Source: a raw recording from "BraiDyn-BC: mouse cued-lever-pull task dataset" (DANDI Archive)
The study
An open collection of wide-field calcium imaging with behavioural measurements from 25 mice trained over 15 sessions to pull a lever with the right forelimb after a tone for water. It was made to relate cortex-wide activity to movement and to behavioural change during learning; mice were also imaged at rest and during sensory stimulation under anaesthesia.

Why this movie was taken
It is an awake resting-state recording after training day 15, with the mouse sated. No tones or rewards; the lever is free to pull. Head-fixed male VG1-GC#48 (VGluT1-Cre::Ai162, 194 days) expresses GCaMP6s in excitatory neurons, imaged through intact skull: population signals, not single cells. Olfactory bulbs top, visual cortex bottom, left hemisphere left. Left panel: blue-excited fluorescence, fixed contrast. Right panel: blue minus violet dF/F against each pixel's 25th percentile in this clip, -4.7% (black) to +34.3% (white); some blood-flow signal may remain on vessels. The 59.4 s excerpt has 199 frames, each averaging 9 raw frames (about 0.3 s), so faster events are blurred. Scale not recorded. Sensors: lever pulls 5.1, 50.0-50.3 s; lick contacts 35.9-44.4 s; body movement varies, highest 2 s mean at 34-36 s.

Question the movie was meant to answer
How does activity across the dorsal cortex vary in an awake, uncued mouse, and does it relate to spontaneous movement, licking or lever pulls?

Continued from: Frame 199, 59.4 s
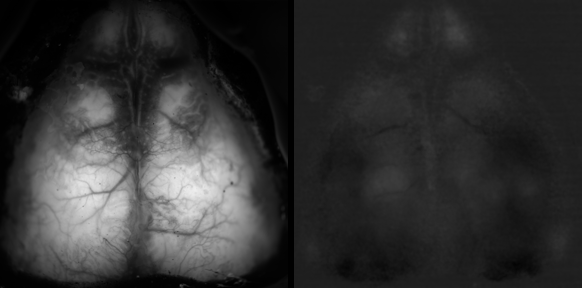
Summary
Excitatory neurons across the dorsal cortex receive sensory, motor and neuromodulatory drive. Their firing raises calcium, which GCaMP6s reports as slow population signals. In this sated mouse, the cortex alternated between quiet, local activity and broad events. Visual cortex was often active on one side, as on the left at 0.0 s. Nearly the whole cortex activated with the first lever pull (5.1 s), without a pull or lick (15.9 s), and around the second pull (50.1-50.7 s). Many events settled into paired trunk-hindlimb/parietal patches, probably through continuing body-sensory input; weak remnants persist at 30.3 s. Around the strongest body movement, activity spread into lateral somatosensory cortex (34.5-35.4 s), and frontal-lateral activity then continued through licking. Several events emptied from front to back, leaving posterior activity at 46.2 s and 57.0 s. By 59.4 s most cortex was quiet. Residual blood-volume signal may have deepened some frontal troughs. The olfactory bulbs followed partly separate timing.

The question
The movie answers this in part, and most clearly for body movement. Uncued activity varies within seconds, from near silence (30.3, 59.4 s) to almost cortex-wide activation (15.9 s), with changing regional and hemispheric patterns. Average cortical activity follows the load sensor's two-second means (correlation 0.84 over 30 bins, 0.81 without the pull and lick periods; no time-shifted comparison exceeded 0.30), and the relation is strongest in the trunk-hindlimb/parietal patches. Three other recordings give 0.59-0.81. Other work likewise finds widespread movement and arousal signals in mouse cortex (PMC11136495). Both pulls coincide with broad activation (5.1, 50.1 s), but similar events occur without pulls or licks when the body moves (16.5, 26.7, 54.6 s). The second pull is preceded by activity from 48.6 s while the load sensor is quiet, so some activity precedes movement. Strong lateral activity at 35.4 s precedes licking, then weakens with body movement as licks continue. Large visual events at 1.5 and 12.0 s occur with little recorded movement. Two pulls, one licking bout and two-second movement averages cannot separate movement, arousal and feedback, or establish cause.

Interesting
1. The olfactory bulbs usually follow cortex by about 0.6 s and stay active as it empties (16.5-18.9, 57.0 s), although they sometimes rise earlier (53.4 s); a 0.3-0.6 s lag also appears in three other recordings. Bulb output neurons follow the sniff rhythm even without odour (PMC7378796), so sniffing may couple them to movement. The two bulbs can also part, with the left low at 42.0 s and the right at 48.9-49.5 s, which may reflect unequal nasal airflow. I am confident they differ in timing, but unsure of the cause; recording respiration and testing odour-free air or nasal occlusion would help.

2. Visual cortex often activates on one side at a time (left at 0.0 and 40.5 s, right at 10.8-12.0 s). Its left-right correlation (0.82) is lower than in every other region measured (0.93-0.98). Gaze shifts or lateralised input could explain this. The asymmetry is clear, its cause uncertain; eye tracking in light and darkness would separate visual input from internal drive.

3. Trunk-hindlimb/parietal patches often outlast frontal activity, can start on one side before becoming bilateral (54.6-55.5 s), and follow body movement most closely (0.86-0.88). This may reflect postural feedback. I am fairly confident in the pattern, less in the explanation; limb and trunk tracking, passive limb movement and better haemodynamic correction could test it.

